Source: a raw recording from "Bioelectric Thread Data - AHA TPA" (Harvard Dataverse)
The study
The authors seed fibrin threads with human iPSC-derived cardiomyocytes (WTC-GCaMP6f line) and 5% cardiac fibroblasts, intended to carry excitation between pieces of heart tissue. The collection was made to measure electrical and calcium properties under different fabrication conditions.

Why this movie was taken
It is one of repeated, non-independent trials on one thread, unpaced or paced at 0.5-2 Hz; here 1.9 Hz, in RPMI/B27 (inferred from file names). The pacing site is logged as "top right". Four panels show one field. Top: di-4-ANEPPS voltage-dye camera, raw (left) and -dF/F, 0-2% (right), dominated by motion and vibration and not a reliable voltage readout. Bottom: GCaMP6f, raw (left) and dF/F, 0-21.4% (right), brighter when calcium rises. Channel identities are inferred. Change runs black-purple-orange-pale yellow against a running baseline (2 s top, 4 s bottom), lightly smoothed. The 409 frames are 20 ms averages of 1 ms frames, 0-8.18 s, the whole recording; 60 µm per pixel, logged 12 mm field. The trigger logs 16 pulses, first at 0.28 s, then every 0.526 s; a stimulus does not imply a response. Motion is uncorrected, glow beside tissue may be scattered light, and use of a contraction blocker is not recorded.

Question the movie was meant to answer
Does calcium in the thread change during pacing, where and in what order along it, and how does its timing relate to the stimuli?

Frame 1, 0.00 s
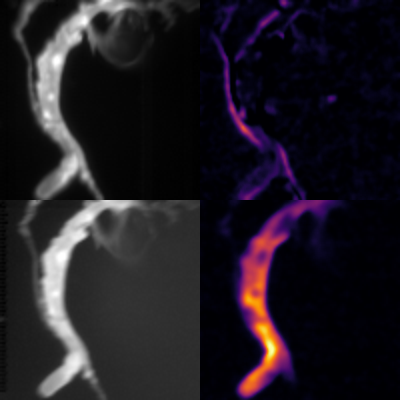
The tissue is a fibrin thread carrying human iPSC-derived cardiomyocytes and a few cardiac fibroblasts, and it is meant to work as a living cable. In working cardiomyocytes, an action potential opens L-type calcium channels, the entering calcium triggers further release from the sarcoplasmic reticulum, and myofilaments contract until pumps and the sodium-calcium exchanger clear it. Gap junctions hand the depolarization to the next cell. GCaMP6f reports the calcium step, with a lag from its own kinetics. Pacing at 1.9 Hz leaves only 526 ms per cycle, so it tests whether each stimulus from the upper-right end captures the thread and whether the cells recover in time.

The cells are already in a calcium transient, although the first logged pulse is 0.28 s away. GCaMP6f dF/F is raised along the whole thread, most in the lower bend, less in the stubby lower branch and least at the upper end near the pacing site; the thin side strands barely signal, though the display damps dim tissue. This beat was probably driven by pulses given before the log begins: in two unpaced recordings the same thread fired only once in 8 s, and a repeat at 1.9 Hz also opens in mid-beat. One frame cannot say whether the lower thread fired later, relaxes more slowly or simply has a larger transient. The edge-bound signal in the voltage channel fits tissue movement, so I draw no electrical conclusion from it.

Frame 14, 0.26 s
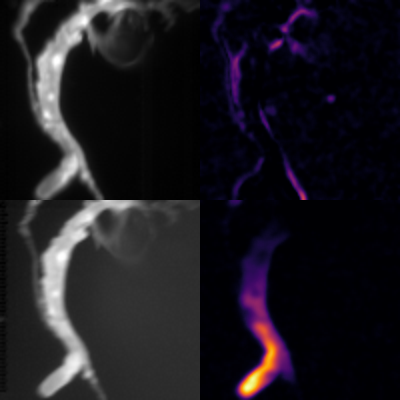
The beat is ending from the top down: cardiomyocytes nearest the pacing end clear calcium first, while the lower branch is still filling. GCaMP6f dF/F fades at the upper end almost to baseline by 0.26 s and falls more slowly through the middle. Over the first 0.2 s it rises toward the lower branch tip, then stays high there. Because the tip was still climbing while the upper thread declined, later activation must explain part of the difference, probably an action potential conducted down the thread through gap junctions.

This order fits a beat launched at the upper end by an unlogged pulse. It does not look like this thread's own spontaneous beats, which in two unpaced recordings began in the lower middle and ran both ways. Clearance is presumably by SERCA and the sodium-calcium exchanger. Cells at the pacing end have therefore nearly recovered just before the 0.28 s pulse, the upper curve still holds about a fifth of its transient, and the branch is still loaded.

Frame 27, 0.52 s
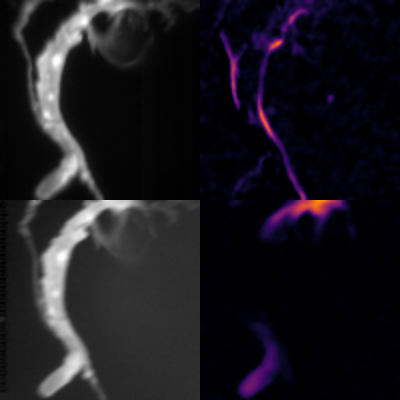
A new beat is entering the thread from the pacing end while the lower branch is still finishing the last one. After the 0.28 s pulse, GCaMP6f dF/F appears faintly at the upper-right end at about 0.34 s, is clear by 0.40 s, and by 0.52 s its front has reached the upper curve. Its advance of roughly 3 mm in 0.12 s suggests only 2-3 cm/s, slow but plausible for weakly coupled, immature cardiomyocytes; stem-cell cardiomyocytes on fibrin microthreads conducted at about 4 cm/s a week after seeding (PMC6004416). The timing fits capture. One beat cannot exclude a coincidental spontaneous one, but spontaneous beats in the unpaced thread began in its lower middle, not here.

The branch clears calcium steadily through the same period, with no new rise, and the middle thread is near baseline. Cells there have probably regained enough excitability to carry the front onward. The voltage channel's inner-edge signal grows where calcium is still low, which could be the thread being pulled, but vibration also moves this edge when the thread is at rest.

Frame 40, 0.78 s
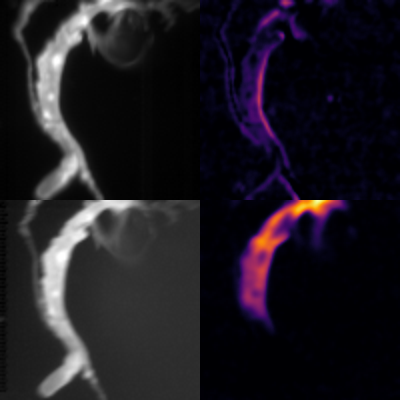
The beat is travelling down the thread, with each stretch of cardiomyocytes starting its calcium transient after the one above, as expected of cell-to-cell conduction through gap junctions. The GCaMP6f front covers the upper curve and most of the middle thread, about 6 mm in 0.26 s, or 2-2.5 cm/s. This supports the earlier speed estimate, with no visible slowing on the way. Behind the front, dF/F keeps climbing: cells at the pacing end take almost 0.4 s from first rise to peak. Release is therefore probably slow or staggered among immature cells, and smoothing and indicator kinetics add to this.

The lower branch has lost about nine tenths of its old calcium signal by 0.70 s, before the front arrives, so the cells there are probably becoming excitable again.

The pacing end is still near its calcium maximum at 0.78 s, just before the pulse due at 0.81 s. Its cells had almost recovered before the previous pulse, so the coming one may find them refractory. Calcium alone cannot show that, but failure to capture every pulse is now a real possibility.

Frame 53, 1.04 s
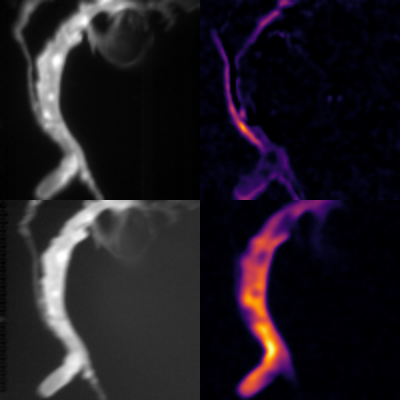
The beat completes its run down the thread while the pacing end recovers without answering the 0.81 s pulse. The GCaMP6f front crosses the lower bend by about 0.86 s, enters the branch near 0.92 s and fills it to the tip by about 1.00 s, keeping an even 2-2.5 cm/s throughout. The branch, which had cleared most of its old calcium, was excitable again.

Cardiomyocytes at the pacing end only clear calcium, falling steadily through 1.04 s. The previous pulse was followed by a visible rise within about 0.06-0.12 s, so this one probably found cells still refractory. Weak stimulus coupling alone is a poorer explanation, because at 0.5 Hz every pulse starts a beat in this thread. Alternate-pulse capture is now a good guess, to be tested at 1.33 s.

The lower bend reaches the highest dF/F, through continued release and perhaps tissue movement: the voltage channel's edge signal has switched to the thread's outer side, as if the pull had reversed when the lower cells activated.

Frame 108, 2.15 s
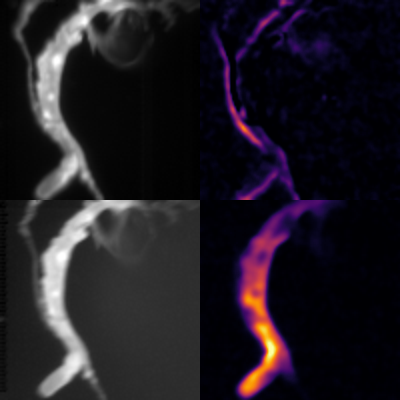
The pacing end now answers every second pulse, so the alternate-capture guess holds so far. After the 1.33 s pulse, GCaMP6f dF/F is faint at the upper end by 1.40 s and strong by 1.60 s. The 1.86 s pulse brings no new rise: cells there only clear calcium through 2.15 s. The new beat then repeats the last one, with its front in the middle thread at 1.78 s, at the lower bend by 1.96 s and in the branch tip by 2.15 s, so conduction looks unchanged.

At the effective pulse the pacing end had nearly emptied, while the branch was still full; it kept clearing and had lost about nine tenths of its signal by 1.78 s, before the front arrived. Refractoriness probably explains the skipped pulses: each finds the pacing end near its calcium maximum.

Beats thus start about 1.05 s apart. The beat already under way at 0 s fits the same rhythm, which points to pacing that began before the log. An intrinsic rhythm near 1 Hz is unlikely, because in two unpaced recordings this thread fired only once in 8 s. Intrinsic beats would also drift against the pulses; 2.39 s is the next test.

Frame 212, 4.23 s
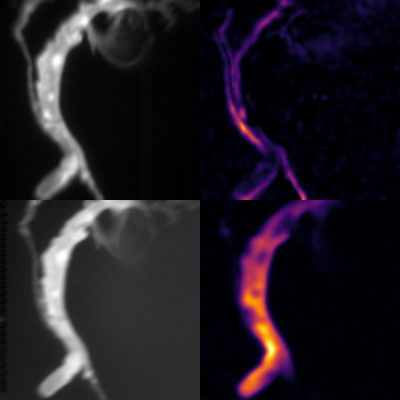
The thread is locked in a stable 2:1 response, with one conducted beat for every two pulses. At 3.19 and 4.23 s the GCaMP6f pattern nearly matches that at 2.15 s, so the 2.39 s pulse evidently launched a beat and the 2.91 s pulse did not. The 3.44 s pulse is followed by calcium at the pacing end by 3.57 s, in the middle thread by 3.85 s and in the branch tip by 4.23 s. The 3.96 s pulse adds no new rise.

Beats show no obvious drift against the pulses, which favours capture. An independent rhythm would need to lie very close to 0.95 Hz.

Cardiomyocytes at the pacing end hold more than half of their calcium peak for about 0.55 s and more than a tenth for about 0.8 s, so the transient outlasts the 0.53 s pulse interval. If their action potentials are similarly prolonged, alternate pulses would meet refractory cells. Because skipped beats are missing at the pacing end itself, failure probably occurs there rather than farther down.

Similar transients suggest a steady state of calcium cycling, but not full recovery. At 0.5 Hz the same thread makes transients about a third larger, and they take roughly 1.1-1.4 s to clear to a twentieth of their peak, longer than one beat here. Resting calcium may therefore stay slightly raised, and the running baseline would hide it.

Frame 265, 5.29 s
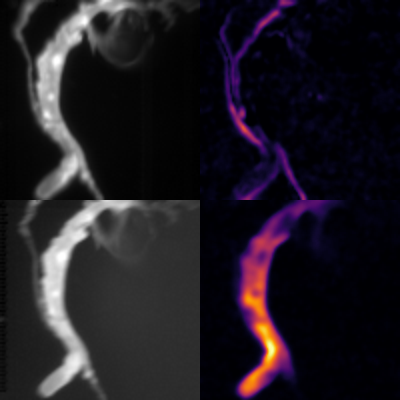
The thread completes one more cycle of the same 2:1 rhythm. The 4.49 s pulse is followed by a GCaMP6f rise at the pacing end by 4.59 s, and the front reaches the middle thread by 4.93 s, the lower bend by 5.11 s and the branch tip by 5.29 s, still at about 2-2.5 cm/s. The 5.01 s pulse adds no new rise; cells at the pacing end are clearing calcium by 5.29 s. The calcium pattern at 5.29 s nearly matches that at 4.23 s, so there is no visible fatigue or drift against the pulses.

At 4.59-4.77 s the thread holds two beats at once: a young one at the top and the old one's tail in the branch, with recovered cells between them. At 1:1 capture, beats would follow too closely to leave such a gap.

Two small spots in the middle thread stay low in dF/F on each beat yet are bright in raw fluorescence, so they are probably dead cells or material whose constant glow dilutes the response.

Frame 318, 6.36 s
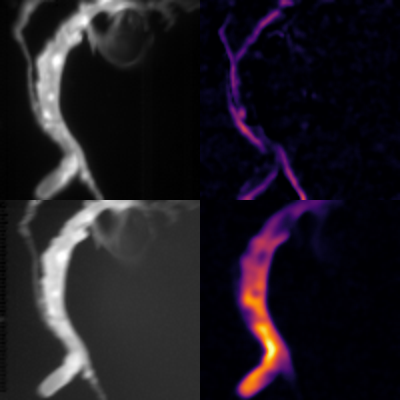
The thread completes another 2:1 cycle with no visible change in rhythm or route. The 5.54 s pulse is followed by GCaMP6f calcium at the pacing end by 5.65 s, in the middle thread by 5.99 s, at the lower bend by 6.18 s and in the branch tip by 6.36 s. The 6.07 s pulse again adds no rise, and the pacing-end cells only clear calcium.

Recovery moves down the thread in the same order as activation, but over a shorter span: the branch tip passes half-maximum about 0.6 s after the pacing end on the rise and about 0.5 s after it on the fall. Transients therefore shorten along the thread, from about 0.55 s at half-maximum at the pacing end to 0.45 s at the tip, so the branch empties late because it fires late, not because its cells clear calcium slowly.

GCaMP6f dF/F at the tip is at baseline for only about 0.2 s before the next wave, and the raw signal is still falling slightly until then, yet the front enters the branch. Conduction there remains reliable at this halved rate.

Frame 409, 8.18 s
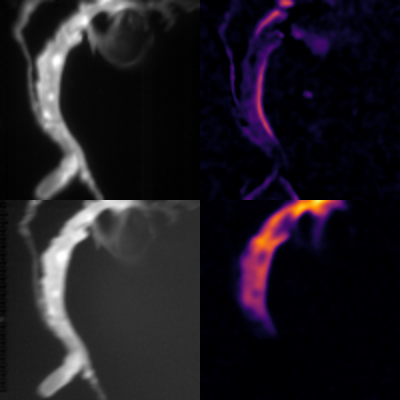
The thread holds its 2:1 response to the end of the recording. The 7.12 s pulse arrives with pacing-end cells near their GCaMP6f maximum, and they only clear calcium afterward, reaching baseline by 7.66 s. The 7.65 s pulse finds them recovered: calcium rises there by 7.78 s, and the front has run about 10 mm, to the lower middle thread, by 8.18 s, roughly 2.2 cm/s. The previous beat reached the branch tip by about 7.40 s, and the branch empties between 7.92 and 8.18 s, ahead of this new front.

The delay from effective pulse to calcium rise at the pacing end has stayed constant within about 5 ms since the first beat. An independent pacemaker would need to match half the pacing rate within about 0.1%, and the unpaced thread fired only once in 8 s, so capture of alternate pulses is much likelier. Refractoriness at the pacing end remains the best explanation for the skips, though without reliable voltage it is unproven. The last pulse, at 8.18 s, cannot be judged.

The voltage channel's edge signal again moves outward as the lower thread activates, then back inward during recovery, which supports alternating mechanical pull on top of background vibration.

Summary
The fibrin thread works as a slow biological cable. Its cardiomyocytes pass excitation from cell to cell, presumably through gap junctions, and each stretch raises and then clears calcium in turn. A beat is already under way at 0 s, probably from pulses before the log, and clears from the top down. The 0.28 s pulse is followed by calcium at the upper-right end by about 0.34-0.40 s. That front reaches the lower bend near 0.86 s and the branch tip near 1.00 s, at an even 2.3 cm/s or so. The 0.81 s pulse adds no beat, probably because it meets refractory cells: their calcium is near its maximum. The 1.33 s pulse starts the next beat, and this 2:1 pattern lasts to 8.18 s. The lower bend fires every 1.05 s with nearly identical transients: peak dF/F falls by only a few percent over the recording, without beat-to-beat alternation. Calcium handling is thus steady at about 0.95 Hz, but at reduced size: at 0.5 Hz the same thread follows every pulse with transients about a third larger.

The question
Partly answered, with a clear calcium result. Calcium changes along the whole main thread and branch, while the dim side strands cannot be judged well. The order is upper-right end, upper curve, middle, lower bend, then branch tip (0.52, 0.78 and 1.04 s; again at 2.15, 5.29 and 8.18 s). Beats follow alternate pulses: rises appear about 0.06-0.13 s after effective pulses, and the lower bend follows about 0.5 s later. Delays stay constant within about 5 ms at the pacing end. Without pacing the thread fired once in 8 s, from its lower middle outward in both directions, so this top-first rhythm is almost certainly captured. Refractoriness is inferred without reliable voltage. Because waves enter at the field edge, failure could also lie just outside it. The final pulse cannot be judged.

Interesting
1. The thread's entry region needs between 0.53 and 1.05 s to respond again. Prolonged action potentials would explain this. Weak stimulus coupling alone would not, because all four pulses captured at 0.5 Hz; there the first rise also came about 0.035 s sooner, as if cells here were less recovered. I am confident of the 2:1 pattern and less so of its cause. Stepped pacing rates, premature pulses and stronger stimuli, with voltage recorded under a contraction blocker, would separate these.

2. Conduction is so slow that crossing the visible thread takes about 0.6 s, longer than one pulse interval, so a young beat and an old one coexist (0.52 s). It is a little faster, about 2.7 cm/s, at 0.5 Hz, so rate accounts for only part of the slowness. Sparse gap junctions or low sodium current are likely guesses; in other work, stem-cell cardiomyocytes on fibrin microthreads sped up from about 4 to 24 cm/s between days 7 and 21 (PMC6004416), so youth may matter. The speed is fairly secure, the cause is not. Connexin-43 staining, cell-alignment imaging and sodium-channel block could test it.

3. The lower bend has the highest dF/F on every beat, with the branch tip close behind; both reach the top of the display scale. The bend also leads in the unpaced beats. Stronger calcium release, denser living cells or bending of the thread could each cause this. The location is fairly certain, the meaning is not. Blocking contraction, adding a ratiometric calcium reference and mapping cell density would distinguish them.

